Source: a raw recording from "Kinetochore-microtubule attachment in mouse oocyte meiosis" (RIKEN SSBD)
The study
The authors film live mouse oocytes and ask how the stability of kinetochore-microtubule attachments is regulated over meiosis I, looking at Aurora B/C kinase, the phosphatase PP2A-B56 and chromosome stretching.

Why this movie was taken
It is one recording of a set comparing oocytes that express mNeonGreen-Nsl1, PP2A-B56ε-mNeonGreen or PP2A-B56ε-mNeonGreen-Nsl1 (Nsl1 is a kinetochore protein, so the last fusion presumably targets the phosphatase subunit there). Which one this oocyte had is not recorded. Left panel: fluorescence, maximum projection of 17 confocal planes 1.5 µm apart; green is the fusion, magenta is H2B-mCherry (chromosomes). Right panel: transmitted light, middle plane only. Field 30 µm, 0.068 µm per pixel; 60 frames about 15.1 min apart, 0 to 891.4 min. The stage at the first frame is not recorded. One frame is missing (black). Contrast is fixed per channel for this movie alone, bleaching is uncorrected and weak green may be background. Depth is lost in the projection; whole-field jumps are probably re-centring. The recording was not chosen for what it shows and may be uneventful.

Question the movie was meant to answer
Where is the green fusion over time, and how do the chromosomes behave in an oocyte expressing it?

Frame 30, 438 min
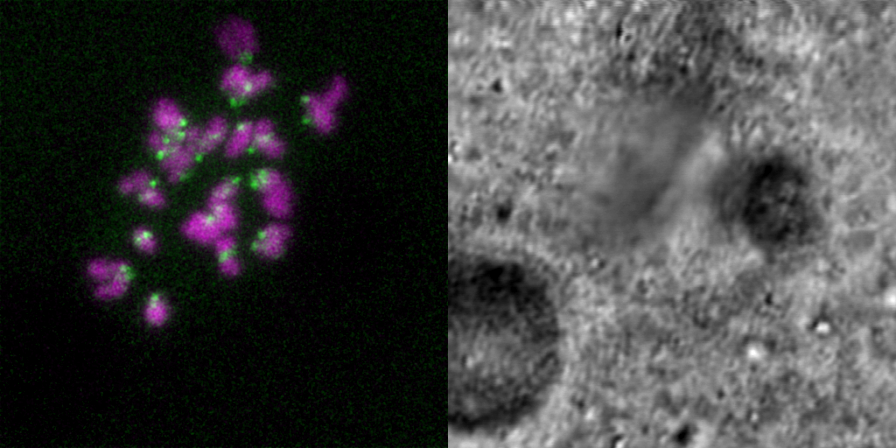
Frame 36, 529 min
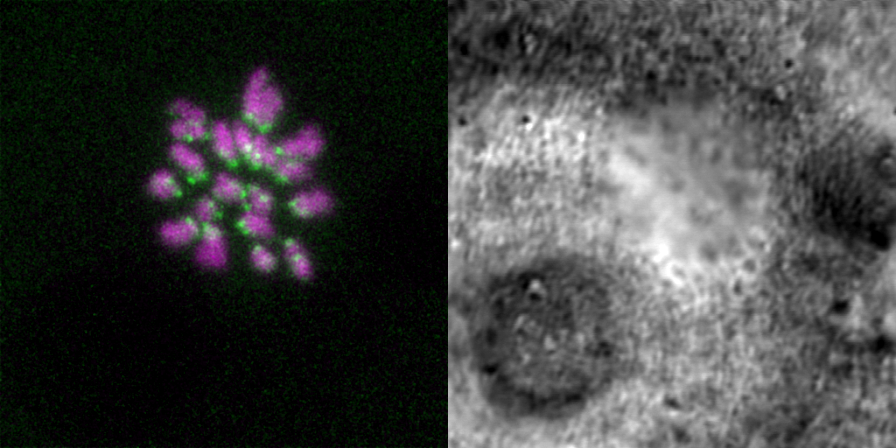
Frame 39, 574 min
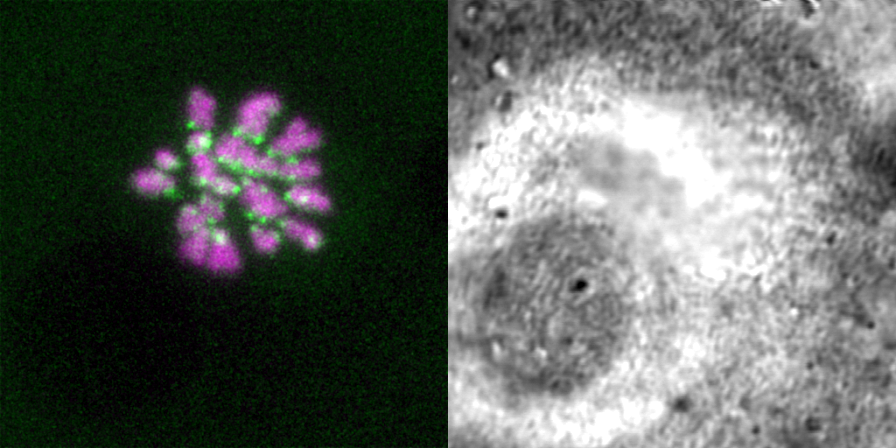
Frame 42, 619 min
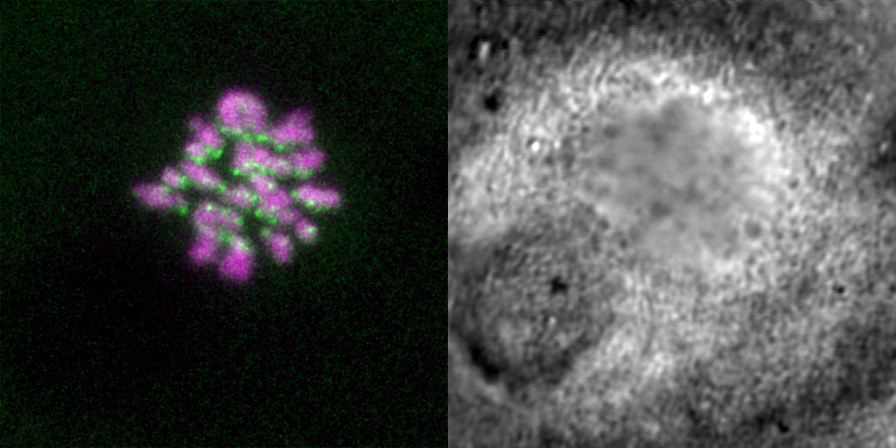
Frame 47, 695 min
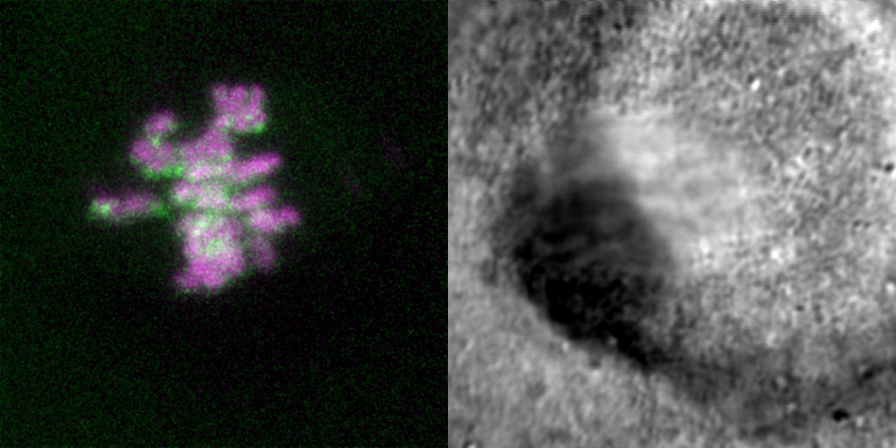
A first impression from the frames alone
During meiosis II the fusion spreads from kinetochores over whole egg chromosomes, but not over the presumed polar-body chromosomes. Seen: at 438–499 min the fusion is mainly punctate. From about 529 min it also covers arms, and by 695–891 min whole rods carry it and puncta stand out less. The second set at 710–725 min is condensed and H2B-positive but has only faint puncta, arguing against H2B crosstalk. Inference: a chromosome-wide receptor such as a shugoshin or chromosomal passenger pool may recruit it during long arrest, or excess fusion may spill over once kinetochores saturate. The polar body could simply contain little free fusion, and depth may dim it.

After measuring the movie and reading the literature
Green fusion gradually coats arrested egg chromosomes
In three of four filmed mouse oocytes a fluorescent fusion that starts as dots at kinetochores also comes to coat the egg's chromosomes during hours in meiosis II; the fourth showed no clear coating for as long as its chromosomes could be followed, and why this happens is untested.

Three tests that the mechanism needs could not be run: the construct in each oocyte is unrecorded, no endogenous B56ε or receptor was imaged, and the one negative oocyte, L2, leaves the field before late meiosis II. What follows is a localisation result in 3 of 4 oocytes, with an inferred cause.

In the main movie the green fusion begins at kinetochores and later covers the egg's chromosomes. Away from puncta, green relative to H2B is 0.05 in early meiosis I, 0.11 just before anaphase, 0.31 a few hours later and 0.69 at the end. It is disturbed around anaphase, when chromosomes compact and reopen. Isolated chromosomes are coated along their length, so plate overlap in the maximum projection did not create it, although the projection hides whether the coat is axial or superficial. Two other oocytes repeat the build-up, to 0.22 (L17) and 0.54 (L19). L17 is weak: relative to its kinetochores the gain is small and began in meiosis I. L2 shows no clear coating in early meiosis II, with only a small margin over L19.

Presumed polar-body chromosomes have an arm ratio near zero in both oocytes where this could be measured (main, L19); L17 is contaminated by the midbody and some early frames show little contrast. This excludes simple H2B crosstalk. It does not show a chromosome-state difference, because polar-body cytosol has little green, also in L2.

All three positive oocytes also form a bright green midzone or midbody at anaphase I; L2 showed none comparable. KIF4A-bound PP2A-B56 is known at the anaphase central spindle. I infer that the three contain B56ε and that L2 is mNeonGreen-Nsl1, and hence that B56ε is the arm-binding part (55%).

The measurements disagree on why the pool grows. In main, kinetochore excess is flat in meiosis II while arms rise, which suggests overflow; in L17 and L19 it still rises. Background is flat in main and L17 but rises in L19. H2B rises too, so the ratio, not the absolute green, carries the claim. Overexpression remains a serious contributor.

The nearest paper opened is PMC4703885: Cdk1-promoted PP2A-B56 binding to chromosomal RepoMan in mitotic cells. KIF4A is disfavoured. PMC8967304 reports endogenous PP2A-A at MII kinetochores falling with age, which speaks against a growing physiological pool. I found no report of slow coating of MII egg chromosomes, but the source paper beyond its abstract was not available. A physiological pool has about an 18% chance.

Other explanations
(1) Overexpression: continued translation of injected mRNA gives low-affinity chromatin binding without MII-specific biology. About 55% as a contributor; overlaps the best explanation and cannot be separated here.
(2) H2B-mCherry crosstalk: about 2%. Main arm/H2B rises over sixfold from late MI to the end and is zero in presumed polar-body chromosomes at half the H2B.
(3) Greening of mCherry under illumination: about 5%. Main polar-body chromosomes and L2 polar-body arms (-0.06 at f50) show none, but polar bodies may have received less light and the L2 egg set is not followed late.
(4) Blur of bright kinetochores or plate overlap as sole cause: about 3%; isolated rods are coated.
(5) Depth change as chromosomes move to the cortex: about 3%; it should scale puncta and arms alike, but in main only arms rise.
(6) KIF4A as receptor: about 5%; two papers find, or argue, that its B56 and condensin/chromosome binding exclude each other.
(7) SGO2: about 15%; B56ε has the proposed motif but centromere enrichment is expected. CPC: about 5%, no direct evidence.
(8) For the polar-body contrast, scarce free fusion there rather than chromosome state: about 75%. Local green is 3-11 against 44-70 in the egg, and L2 polar bodies are also dark in cytosol while puncta persist.

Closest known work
Nearest opened: PMC4703885 (passages): Cdk1 promotes PP2A-B56 binding to chromosome-associated RepoMan in (pro)metaphase. Same kind of chromosome recruitment; differs in mitotic cells and no slow build-up in arrested eggs. Left as new: the time course of a tagged fusion, presumed to carry B56ε, on MII egg chromosomes in 3 of 4 oocytes.
PMC8967304 (passages): endogenous PP2A-A in mouse MII eggs is at kinetochores and falls after 6-12 h ageing; it speaks against a growing physiological pool, though the A subunit and fixed eggs differ.
PMC6398977 (passages): B56α and ε share an Sgo2-binding motif; HeLa, no arm coating in the passages read. PMC12436617 (passages): endogenous PP2A and Sgo2 at centromeres on MI spreads. PMC7072534 (passages): review of PP2A-B56 in MI. PMC7041678 and PMC7108865 (passages): KIF4A-B56 at the central spindle; B56 not with KIF4A on axes early in mitosis. PMC11442388 (opened; terms not found): Aurora B/C in MII. PMC8013787 (passages): shugoshin-PP2A and deprotection. PMC3760824 (abstract only): bovine SGO1 on chromosomes to MII.

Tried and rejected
Rejected as sole causes: crosstalk, greening, kinetochore blur, saturation, plate overlap. KIF4A was my first receptor candidate; dropped after checks. My first version said 'continuous from late MI' and 'kinetochore excess unchanged'; the first fails around anaphase, and the second holds for main MII only.
Measurements not used: whole-field L2 masks from f29 mix egg and polar-body sets (replaced by); L17 f28-38 and L19 f25-31 kinetochore percentiles in a check include the midbody or lose a set; L2 boxed values at f54/f57 held no chromosome signal; L17 f36 polar body contaminated. High early ratios (L2 0.52 at f1-3; brief GVBD peaks in main 0.13 and L19 0.22) are packed chromatin with kinetochores the mask cannot separate. Negative arm values in L2 mark the background limit. L2 also has an unidentified diffuse round green body by the polar body at f44-50.
PROJECTION AND COPY: the maximum projection can put kinetochores over arms and hides whether the coat is axial or superficial; isolated chromosomes and a rise over hours argue that it did not create the signal. Smoothing and display clipping may distort local background. Uncorrected bleaching would lower green, not raise it.

